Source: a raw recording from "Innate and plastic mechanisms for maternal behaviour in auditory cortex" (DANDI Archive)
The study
Mouse pups away from the nest emit ultrasonic distress calls, and virgin females can learn to retrieve them while co-housed with a mother and litter. The authors imaged calcium in excitatory or inhibitory neurons of female auditory cortex during pure tones, recorded pup calls and tempo-morphed calls, to ask how much call sensitivity is innate and how experience and oxytocin shape it.

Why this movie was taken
It is one of many recordings across animals and sounds, not chosen for what it shows. Mouse EV38 (C57BL/6) is a pup-experienced virgin; left auditory cortex, in vivo, two-photon. The single grey panel shows a calcium indicator (type not recorded) in excitatory neurons, brighter as calcium rises with firing. Pup calls with changed inter-syllable intervals were played; sound times are not stored. The session name includes 61f, listed as a prototype call. The clip covers 0 to 59.14 s, 232 frames about 0.26 s apart, from raw frames 819-1052 of 2020. A 3-frame running mean (0.8 s) and slight smoothing blur fast changes; contrast is fixed; motion and bleaching are uncorrected. Scale is not recorded.

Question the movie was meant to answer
Which excitatory neurons, if any, change in calcium while tempo-morphed calls are played, when and how strongly?

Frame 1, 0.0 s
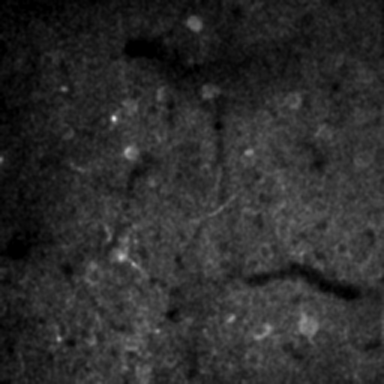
This patch of left auditory cortex holds excitatory neurons whose cell bodies, dendrites and axons carry a calcium indicator, fed by blood vessels that appear as dark, unlabelled channels. When such a neuron fires, voltage-gated channels admit calcium, which rises quickly and is then pumped out over hundreds of milliseconds or longer, so the indicator reports bursts better than single spikes. Thalamic and local inputs, balanced by unlabelled inhibitory neurons, determine which cells respond to a sound. The experiment asks whether calls with altered syllable spacing still drive these cells in a female that has lived with pups.

At the start, most neurons look quiet: many somata are faint rings around a dark nucleus, typical of indicator kept in the cytoplasm, barely brighter than the surrounding neuropil of fine processes. A few cells are brighter and filled through the nucleus, including a large one below the long vessel with a process leaving its body. In other work, nuclear filling often marks heavy expression or poor health, so their brightness need not mean firing. Thin bright segments are probably dendrites or axons crossing the imaging plane. One frame cannot separate resting indicator level from activity; only later rises and decays can.

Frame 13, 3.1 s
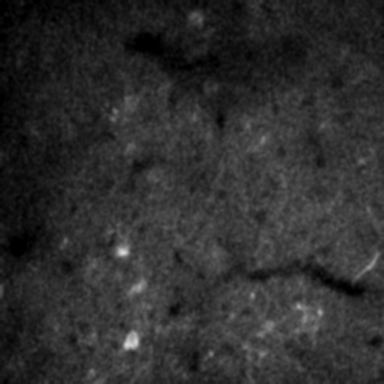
Some neurons were recovering from earlier firing when the clip began, and one then fires a burst. A round soma left of centre dims steadily over the first 2 s, and the long process at mid-field and the one leaving the bright left-hand cell fade within about 1 s. This fits pumps clearing calcium while the landmarks hold still, so my first note underplayed activity: some of that initial brightness was calcium, not just expression. A small spot at far left flashes at about 1.5-2.0 s, probably a stretch of dendrite or axon.

At 2.3 s the compact soma at lower left brightens abruptly from a faint ring, while vessels, the ring-shaped cell above it and the large cell below the long vessel are still sharp. It peaks near 2.8 s, so the rise began before the tissue moved and calcium entry explains it best. From about 2.8 s the brain shifts: vessels move, several somata fade together and the large cell loses its filled outline. The bright left-hand soma, the elongated profile below it and the process beside the vessel, which appear around then, may only have come into focus. Without sound times, none of this can be assigned to a call.

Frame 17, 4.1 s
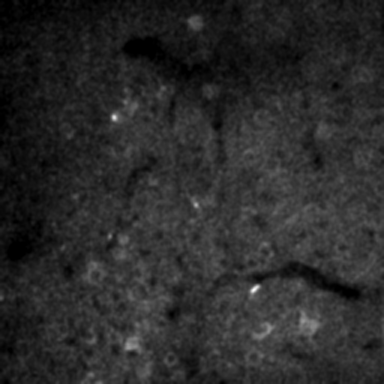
The brain settles back after its shift, while the lower-left soma clears the calcium from its burst. Between 3.6 and 3.8 s many somata reappear together as faint cytoplasmic rings, the long vessel sharpens and the process beside it disappears. The bright left-hand soma gives way to two dim round profiles, and the elongated one below it vanishes; calcium clearance would dim a cell but leave its outline, so these two mainly left focus. The lowest bright soma behaves differently. It dims gradually through the whole second, still in place after the landmarks have returned, which fits pumps clearing calcium after firing, although the shift briefly distorts its outline.

A short segment under the vessel and a spot at upper left brighten from 3.6 s. Both are still bright at 4.1 s, when the landmarks again match those of the first 2 s. The segment was dark then, so it is probably a dendrite or axon filling with calcium. The spot was bright before the shift too, so its return may be only refocusing. Brain movement often accompanies an animal's movement, though none is recorded here.

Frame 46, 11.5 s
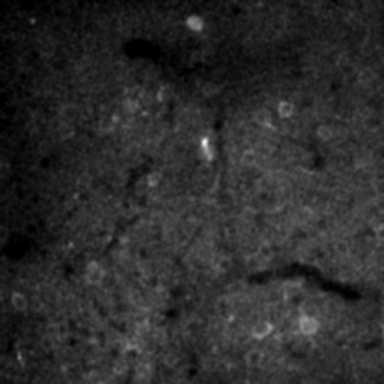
Several neurons fire in turn during these seven seconds, while most somata stay dim. The segment under the long vessel fades within about 1 s of its peak and is nearly gone by 5.9 s with the landmarks still, as expected of calcium clearance. The spot at upper left fades more slowly. An elongated profile beside the thin vertical vessel, perhaps a soma with its dendrite, brightens weakly near 6.7 s, fades, then rises strongly from 10.0 to 11.0 s. A long thin process to its right and fine processes at upper left light up at about 11.0 s, and a ring-shaped soma at upper right brightens by 11.5 s, all with the landmarks nearly fixed.

The brain moves between about 8.7 and 9.5 s, when vessels shift and the large cell blurs. The branched cell and beaded process at left begin to brighten by 8.4 s, before that shift. They peak during it and then decline until about 10.2 s, so firing probably starts the flare and refocusing enlarges it. The soma above the upper vessel also brightens, slightly at 5.6 s and more at 9.2 s, and stays above its earlier level through 11.5 s, which suggests a small burst with slow clearance. None of this can be tied to a call.

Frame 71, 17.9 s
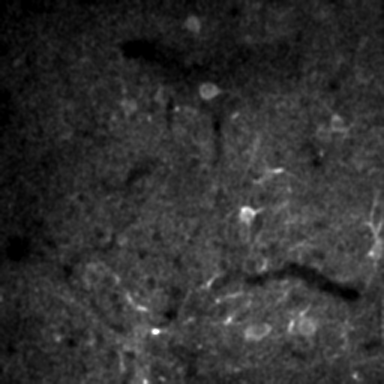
Neurons fire in succession, then many structures light up together at the end. Two neighbours right of the thin vertical vessel come first. The ring-shaped soma at upper right peaks at 13.3 s and a second soma below it at 13.6 s, then both dim in place to faint rings within about 2 s while the vessels hold still. This fits brief bursts followed by calcium clearance, and shared input could explain the pairing.

Beside the crescent-shaped cell under the long vessel, a second soma brightens from about 11.5 s, peaks at 14.8 s and dims by 17.4 s. The two together look like a closed oval, but the vessel and the large cell barely change. Short dendrite-like segments near them and beads at lower left flare at about 14-15 s. A soma beside the top of the thin vertical vessel and a branched process, probably a dendrite, both peak near 15.6 s.

From 17.4 s the soma above the long vessel, the branched cell at the right edge and many processes rise within about half a second, and the last two structures brighten again. Vessels and dim somata keep their places and contrast, so this is probably a coordinated population event rather than refocusing. No sound times link it to a call.

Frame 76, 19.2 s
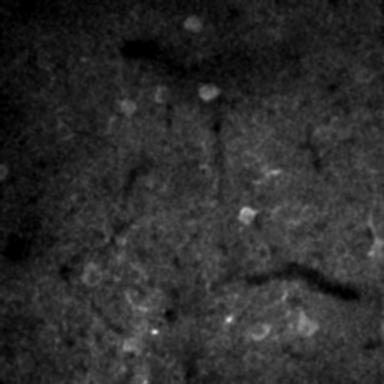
The neurons and processes of the coordinated event are clearing calcium together. The soma above the long vessel brightens a little further to about 18.4 s, then falls to roughly half by 19.2 s in the same place, keeping its rounded body. The branched cell at the right edge, the spot near the small lower vessel, the curved process at lower left and the short segments around the long vessel all peak within the same half second. They fade with a similar time course, to about a third of their peak in roughly 1 s. The surrounding neuropil darkens with them. Shared input followed by calcium extrusion explains this well.

Vessels and dim ring-shaped somata keep their places and contrast through the rise and the fall, so a change of depth is unlikely to cause it. The closed oval below the long vessel opens into a crescent as the neighbouring soma dims again. The large cell's outline does change slightly, becoming more angular by 18.7 s, so a small drift may modify some details. The soma beside the top of the thin vertical vessel dims more slowly, perhaps because calcium remained from its earlier burst. Whether a call drove the event remains unknown.

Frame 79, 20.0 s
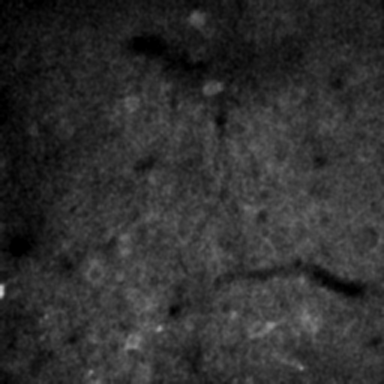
Calcium clearance continues for a moment, then the brain moves and hides the rest. The soma above the long vessel was already down to about half its peak at 19.2 s and dims further by 19.5 s, before the movement is complete. The branched cell at the right edge follows the same course. Their shared decay therefore began with the landmarks still, as expected of calcium extrusion after a common burst; only their final disappearance coincides with the movement.

From 19.5 s the vessels and somata shift together, rightward and slightly up, and landmarks across the whole field lose contrast at 19.7-20.0 s. The long vessel narrows along its left half, as expected if the imaging plane has also changed depth. Below the vessel, the large neuron loses its pyramid-like outline and the crescent-shaped one becomes elongated with a short process, probably another slice through each cell. The bright profile at the left edge, faint at 19.7 s, was probably carried into view by the shift. Firing cannot be judged at the peak of this movement.

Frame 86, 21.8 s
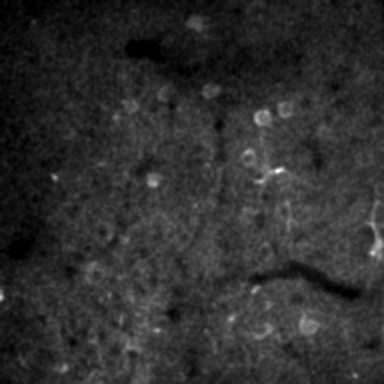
After the brain settles, a dendrite or axon fires, then a group of neurons brightens together. The short segment under the long vessel starts to brighten at about 20.2 s, while the tissue is still returning, but peaks at 20.7-21.0 s, when the landmarks are sharp again. It then fades over about 1 s in place, as calcium clearance would produce. The large neuron regains its filled outline by 21.0 s, as expected once the plane is back.

From about 21.0 s several structures rise within the same second. They are two ring-shaped somata at upper right, a third below them, the branched process near it, the branched cell at the right edge and a small soma beside the short oblique vessel. The crescent-shaped and large cells and the vessels barely change meanwhile. Calcium entry driven by shared input fits this better than refocusing, which should alter the dim landmarks as well. Some members took part in the events near 13.6 and 17.9 s and others did not, so the active group changes from one event to the next. That would be expected if different inputs recruit overlapping sets of neurons, but no sound times show what those inputs were.

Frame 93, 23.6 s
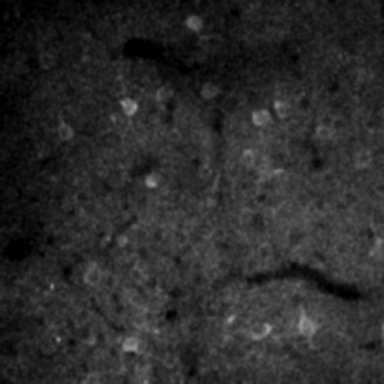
Most of the group that rose together is now clearing calcium, while an upper-left soma begins to fire. The branched dendrite peaks at 22.0 s and dims in place to about a third over 1.3 s. The small soma beside the short oblique vessel peaks at the same time and fades more slowly, still as a round body at 23.6 s. The right-edge cell falls to a quarter of its peak by 23.6 s. The brightest upper-right ring stays bright until 22.8 s, looking filled as it does so, and then dims as well. These staggered but monotonic declines in fixed positions are the decay I wanted, and they favour firing.

The landmarks match their average appearance especially well around 23 s, so a change of depth cannot account for the exchange of bright cells. Small outline changes, such as the large neuron's more angular shape, leave room for slight drift only. From 22.8 to 23.6 s the angular soma at upper left doubles its signal above the surrounding neuropil, with its outline growing clearer, probably because calcium is entering. It rises while the others fall, so it follows a different input or a delayed one.

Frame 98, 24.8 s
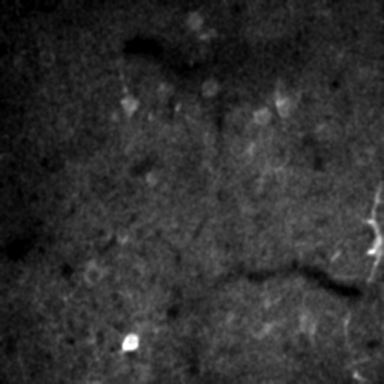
The compact soma at lower left is probably firing a burst, its second strong one after that at 2.3 s. It brightens steadily in place from 24.1 s and by 24.8 s far outshines every other soma, while the ring-shaped cell above it keeps its outline and barely changes. Calcium entering faster than it is pumped out would produce this; the 0.8 s averaging may stretch an abrupt onset. The brain begins to shift only at about 24.6 s, when the soma is already near its peak.

The right-edge branched cell rises again from 24.1-24.3 s, before that shift, and its processes brighten through 24.8 s, so calcium is probably entering there too. The short segment above the vessel and the processes at lower right become clear with the shift, while the crescent-shaped and large cells blur, so refocusing may reveal some of them. At upper right, a spot at the base of a process peaks near 24.1 s with the landmarks still and then fades, as a brief burst in a dendrite or small profile would. The broader soma beside it remains, modestly bright. Whether a call drove any of this is unknown.

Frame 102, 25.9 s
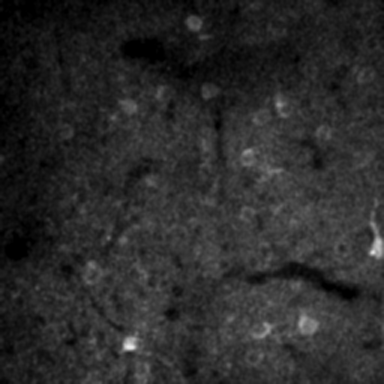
The lower-left soma is probably clearing calcium after its burst, while the imaging plane completes a small shift and return. It stays at its peak through 25.1 s, then falls to about 60% by 25.9 s in the same place. The landmarks are sharp again by about 25.6 s, yet the soma continues to dim, so pumps removing calcium explain the decline better than defocus. Its upper part fades first and its rounded outline shrinks, so the movement, or uneven clearance across the cell, adds some detail. This is the in-place decay expected of firing.

By 25.6 s the crescent-shaped and large cells regain crisp outlines, several faint rings with dark nuclei appear and the thin processes at lower right vanish, mostly because the plane has returned. The right-edge cell keeps brightening until 25.6 s as its lower process is lost, leaving a compact, tapering body with one process, probably a pyramidal soma and dendrite. It dims slightly by 25.9 s. The upper-left angular soma also dims, probably through clearance after its own burst. No call can be assigned.

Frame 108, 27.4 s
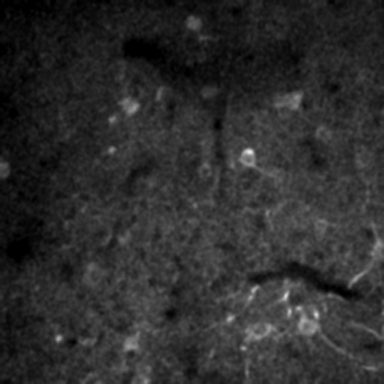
A soma right of the thin vertical vessel and a cluster of dendrites below the long vessel probably fire almost together. The soma sharpens into a bright ring from 26.6 s and peaks by 27.4 s in the same position, with a process leaving it. From 26.9 s short bright segments and long thin processes, probably dendrites or axons, appear around the crescent-shaped and large cells and strengthen steadily to 27.4 s. The angular upper-left soma rises at nearly the same time. Several structures starting within one second suggest shared input.

Away from this cluster the vessels keep their contrast and the dim ring-shaped somata their places, so a general change of depth is unlikely. The long vessel looks less dark along its left tail, possibly because the lit processes beside it add blurred light. The crescent-shaped cell looks like a closed oval again as the soma beside it brightens modestly. The large neuron does change from a filled body to a ring around a dark nucleus, which leaves some room for a small local shift.

The right-edge cell and the lower-left soma keep dimming, as expected of calcium clearance after their earlier bursts.

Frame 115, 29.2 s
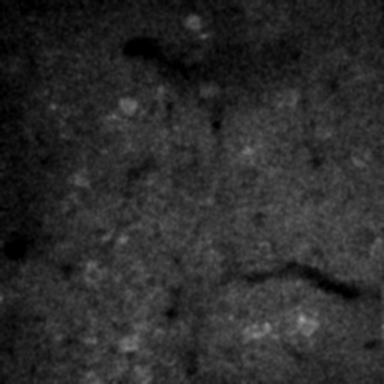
The dendrites and somata that lit up at 27.4 s are clearing calcium, leaving this patch mostly quiet. The thin processes around the crescent-shaped and large cells fade smoothly from 27.6 s and are nearly gone by 28.7 s, a decline of about 1 s like that of the earlier events. As they fade, the long vessel's left tail becomes dark again along its length. The oval beside the crescent-shaped cell opens as the neighbouring soma, brightest near 27.9 s, dims.

The soma right of the thin vertical vessel shrinks from a ring to a smaller disc at 28.2 s and a faint patch by 29.2 s, with the vessels beside it in place. Falling calcium would take its dim margins below the neuropil first, so this supports a burst at 27.4 s; slight drift could add to the change of shape. The angular upper-left soma peaks at 27.6 s and then fades to its resting outline, and the angular upper-right one dims too.

From 28.7 s no soma clearly brightens. Activity in this patch therefore comes in episodes separated by near silence, which a steady drift of the plane would not produce.

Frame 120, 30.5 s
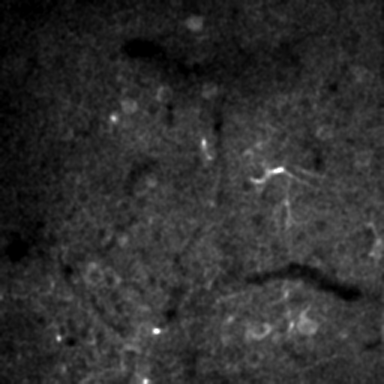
Another group of dendrites or axons probably fills with calcium, after about a second of quiet. Bright processes appear in quick succession: a compact spot near the small lower vessel from 29.2-29.4 s, one beside the upper-left soma at 29.7 s, then, from about 30.0 s, a short segment by the thin vertical vessel and a branched process to its right. The branches are probably dendrites lying in the plane, and the spots could be dendrites or axons crossing it steeply.

The branched process strengthens most between 30.0 and 30.2 s and outshines any nearby soma at 30.5 s. It has flared at the same place near 15.6, 18.2 and 22.0 s and faded each time, as repeated bursts would produce. Throughout this second the vessels keep their contrast and dim somata their positions, so calcium entry is more likely than a new depth. So many structures starting within about a second again suggests common input.

The crescent-shaped and large cells sharpen without brightening much, and few somata join in. Much of the visible activity is therefore in processes, whose cell bodies probably lie outside this plane.

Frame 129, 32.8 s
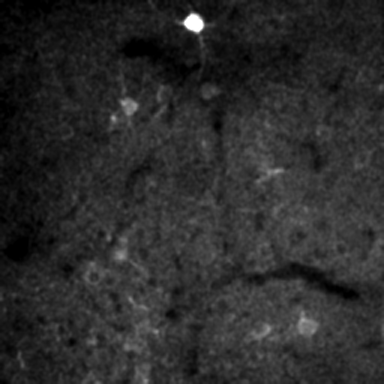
The soma above the upper dark vessel is probably firing a strong burst, the largest so far. It sits in place as a faint disc until 31.7 s, becomes a bright ring around its nucleus by 32.3 s, and by 32.8 s is a saturated disc far brighter than any other cell. A thin process below it, probably a dendrite, lights up too, as expected if calcium rises throughout the cell. Vessels hold their position and contrast, and the crescent-shaped and large cells below the long vessel do not brighten. Saturation hides the peak.

Other cells are active before and with it. The branched process peaks near 30.7 s and then fades in place over about 2 s, its thin lower branches first, as calcium clearance would produce. The curved process at lower left flares at 31.5 s. A left-hand soma above it, with fine processes, brightens by 32.0 s and an oblique process lights near mid-field; all are dimmer or gone by 32.8 s except that soma, which stays moderately bright. The angular upper-left soma roughly doubles its signal in step with the main burst, so the two may share input. Sound timing remains unknown.

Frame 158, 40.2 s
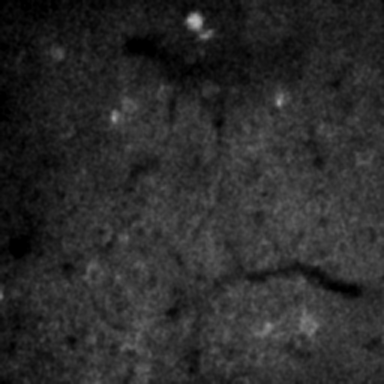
The soma above the upper vessel is probably recovering from a strong, prolonged burst. It stays saturated through about 37.6 s, then dims by 38.9 s and further by 40.2 s, still as a round disc in nearly the same place. This supports my firing reading, and so long a plateau suggests repeated spiking or slow clearance, with saturation hiding any separate peaks. Its dendrite disappears by 34.1 s while the soma is still saturated, which suggests a small change of depth.

A compact profile beside the upper-left soma, perhaps another cell, is a second good candidate: it brightens from 34.1 s, peaks around 35.3-36.4 s and fades by 40.2 s, while the crescent-shaped and large cells hold their outlines until 38.9 s. At upper right, a spot with a vertical process is bright at 38.9 s and dimmer at 40.2 s, but the large cell blurs then, so defocus may contribute. Three short segments seen at 35.3 s, probably dendrites or axons, weaken by 36.4 s. These staggered peaks suggest sparse firing in separate cells rather than one shared response; calls remain unassigned.

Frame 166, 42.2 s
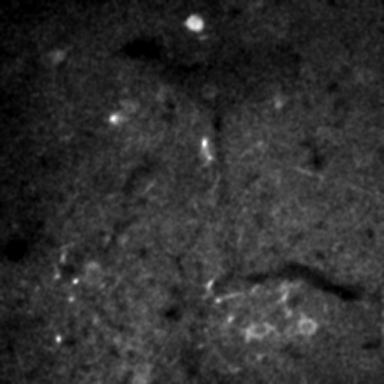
A group of dendrites and somata probably fires together near 42 s. Beaded processes at left and two beads at upper right brighten first, near 41.0 s. From about 41.7 s a larger set rises within half a second. It includes the profile beside the thin vertical vessel, the short segments under and at the left end of the long vessel, and the soma beside the crescent-shaped cell, which makes that cell look like a closed ring. Vessels across the field keep their contrast and dim somata their places, so most of this is calcium entering rather than a new depth coming into focus. The large neuron does show a darker nucleus by 42.2 s, so slight drift may contribute to its outline.

The soma above the upper vessel brightens again, peaking at about 41.9 s, just as the group rises. A renewed burst is likely, since its neighbourhood stays sharp, and shared input could link it to the others. The dimming by 40.2 s was then mainly clearance, although a brief brain movement at about 40 s may have added to it. The compact upper-left profile rises steadily from 41.0 s, perhaps with its own firing. The upper-right beads have already weakened, as expected of brief calcium entry. No call can be assigned.

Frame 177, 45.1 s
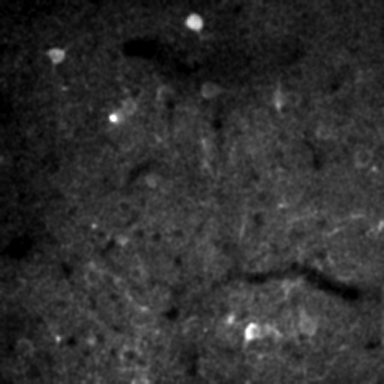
The soma beside the crescent-shaped cell is firing more strongly, while the rest of the 42 s group clears its calcium and a second, smaller group rises. The segments at the long vessel's left end and the left-hand beaded processes fade over about 1 s to 43.3 s with the vessels unchanged, as calcium clearance would produce. The profile by the thin vertical vessel dips and rises once more near 43.8 s, suggesting a second burst.

The soma beside the crescent-shaped cell climbs in steps, from about 42 s to 43.3 s and again after 44.3 s, and is near saturation by 45.1 s as a bright-rimmed body. The crescent-shaped cell itself and the large neuron do not brighten with it, so its rise is not a general change of focus. Repeated bursts adding calcium faster than it is removed would give this staircase.

Between 44.3 and 45.1 s a far upper-left soma and thin processes near the right edge rise too, which again suggests shared input. The large neuron blurs a little then, so a slight depth change may help reveal them. The soma above the upper vessel falls, recovers near 44.3 s and remains bright, which fits repeated firing rather than a single burst.

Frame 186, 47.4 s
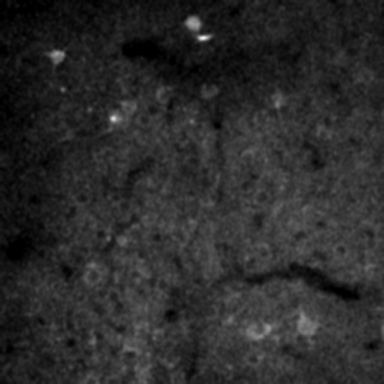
Most active cells are clearing calcium, while one small structure continues to fire. The thin right-hand processes fade within half a second and are gone by 46.1 s. The soma beside the crescent-shaped cell falls to about two thirds of its peak by 45.6 s and to less than a third by 47.4 s, until only the crescent stands out. The vessels are unchanged and the landmarks are among the steadiest of the clip, so this decline is calcium clearance and supports my reading that the cell fired. The large cell regains its pyramid-like outline by 45.6 s, a sign of at most a small shift.

A short segment just below the soma above the upper vessel, probably a dendrite or axon, behaves in the opposite way. It brightens from about 45.3 s to near saturation at 46.8-47.4 s in place, so calcium is entering it locally. The soma above dims meanwhile, so the segment probably belongs to another cell. The far upper-left soma stays fairly bright with slow decay, and the compact upper-left profile fades after about 46.1 s, probably through clearance. A spot at upper right rises modestly near 46 s and falls again. These cells act separately rather than as a group.

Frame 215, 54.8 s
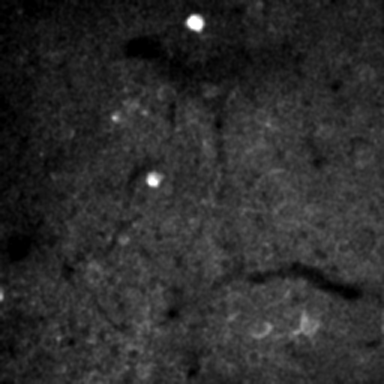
Three neurons fire strongly at different times, and two of them finally together. The soma above the upper vessel re-brightens abruptly from 48.4 s and is largely saturated by 49.2 s, dims moderately until 51.7 s, then rises again by 52.7 s. The compact upper-left profile jumps to near saturation at 49.7 s and declines in steps through 54.8 s, as bursts followed by calcium clearance would produce. Its angular neighbour changes little.

The soma beside the short oblique vessel is indistinguishable from the neuropil through 52.2 s, near saturation by 53.5 s with faint processes above it, probably dendrites, and only slightly dimmer at 54.8 s. The vessels and dim somata hold still as it rises, so calcium entry explains it best. It starts within about half a second of the upper soma's new rise, so the two may share input, but two cells could also coincide by chance.

The curved process at lower left flares near 48.9 s, with a faint beaded process crossing toward the crescent-shaped cell, and fades within about 1 s. The landmarks are steady then too, so this is probably a dendrite or axon firing. None of these events can be assigned to calls.

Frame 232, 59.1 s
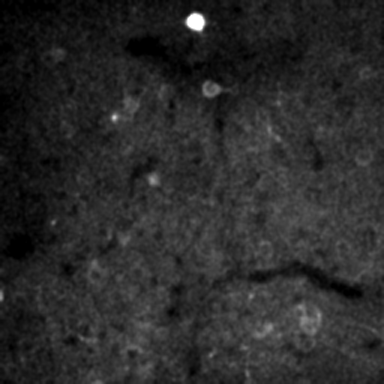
The soma beside the short oblique vessel is probably clearing calcium after its burst, the decay my last note lacked. It dims from about 57 s through 58.4 s in the same place, keeping a rounded outline beside a persistent vessel, and further by 59.1 s. Its brief brightening at 56.3 s coincides with a brain movement at 55.8-56.6 s, when landmarks shift and the large cell blurs, so that step may be a brighter slice rather than a second burst. Branches below the soma, perhaps its dendrites, show only then, so focus contributes to them too.

The compact upper-left profile peaks again near 55.6 s, and a spot at far left brightens by 58.4 s, possibly calcium in a process. At 58.9-59.1 s the ring-shaped soma near the top of the thin vertical vessel, faint until then, brightens in place with a side process, probably at the start of a burst. The vessels hold still, although the large cell below the long vessel becomes a ring around a dark nucleus, so slight drift is possible. The soma above the upper vessel stays saturated. This last stretch shows sparse firing in separate cells, unlike the grouped events earlier in the clip, and no call response can be demonstrated.

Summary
Excitatory neurons in auditory cortex integrate thalamic and local input against inhibition. Firing admits calcium, which pumps then clear, so the indicator reports bursts better than single spikes. Here most somata stayed faint, but at least ten, and many dendrites or axons, brightened and dimmed in place. Typical events rose within about 0.8 s, the limit set by averaging, and fell to a third in about 1 s.

Some of this activity was grouped. At 17.9 s about 28 of 96 bright structures began to rise within 0.8 s, and 14-16 did so near 21.7, 27.1, 30.2 and 42.1 s, more than expected if each were timed independently. Neighbouring processes may belong to one neuron, so the number of cells is smaller. Other cells fired alone: the lower-left soma at 2.3 and 24.8 s, and the soma above the upper vessel from 31.7 s, with dips near 40 and 48 s and saturation at the end.

The brain also moved, at about 3, 9, 20, 25 and 56 s and slightly at 33.6 and 40 s, when landmarks blurred or shifted across the field. Vessels and dim somata held steady during the grouped events, so depth drift cannot explain most of them. It may still have altered outlines, such as the large lower cell's.

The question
The movie answers this partly. It shows which neurons changed and when, but not whether calls drove them. Strong single-cell cases are the soma above the upper vessel (32.8, 49.2 and 52.7 s), the soma beside the oblique vessel (22.0 and 53.5 s), the lower-left soma, the soma above the long vessel (18.4 s) and the soma beside the crescent-shaped cell (14.8 and 45.1 s). The pair at upper right fired near 13.5 s. The strongest reached saturation from faint levels, so their size cannot be measured. Without sound times, and with only one animal, neither call tuning, tempo sensitivity nor an effect of pup experience can be judged.

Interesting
1. Groups of neurons and processes fired together, with a changing membership. Calls could drive them, since repeats of one sound recruit different ensembles in auditory cortex (PMC12685297), but spontaneous or movement-related events could look the same. I am confident about the grouping and not about its cause. Aligning the rises with sound times would test it.

2. The soma above the upper vessel was bright almost continuously from 32.8 s. In a tone recording of the same mouse, apparently of the same field, a matching soma also fired in long bouts but then returned to a low level. An unhealthy, permanently calcium-loaded cell is therefore less likely than repeated bursts with slow clearance, though the order of the recordings is unknown. Cell-attached recording would help.

3. The brain jumped briefly several times and returned. Movement of the animal might cause this; shifts of several micrometres are known in awake mice (PMC7318612). I am confident about the shifts but only guessing their cause. Video of the animal, with a calcium-independent vessel marker, would separate movement, arousal and sound responses.

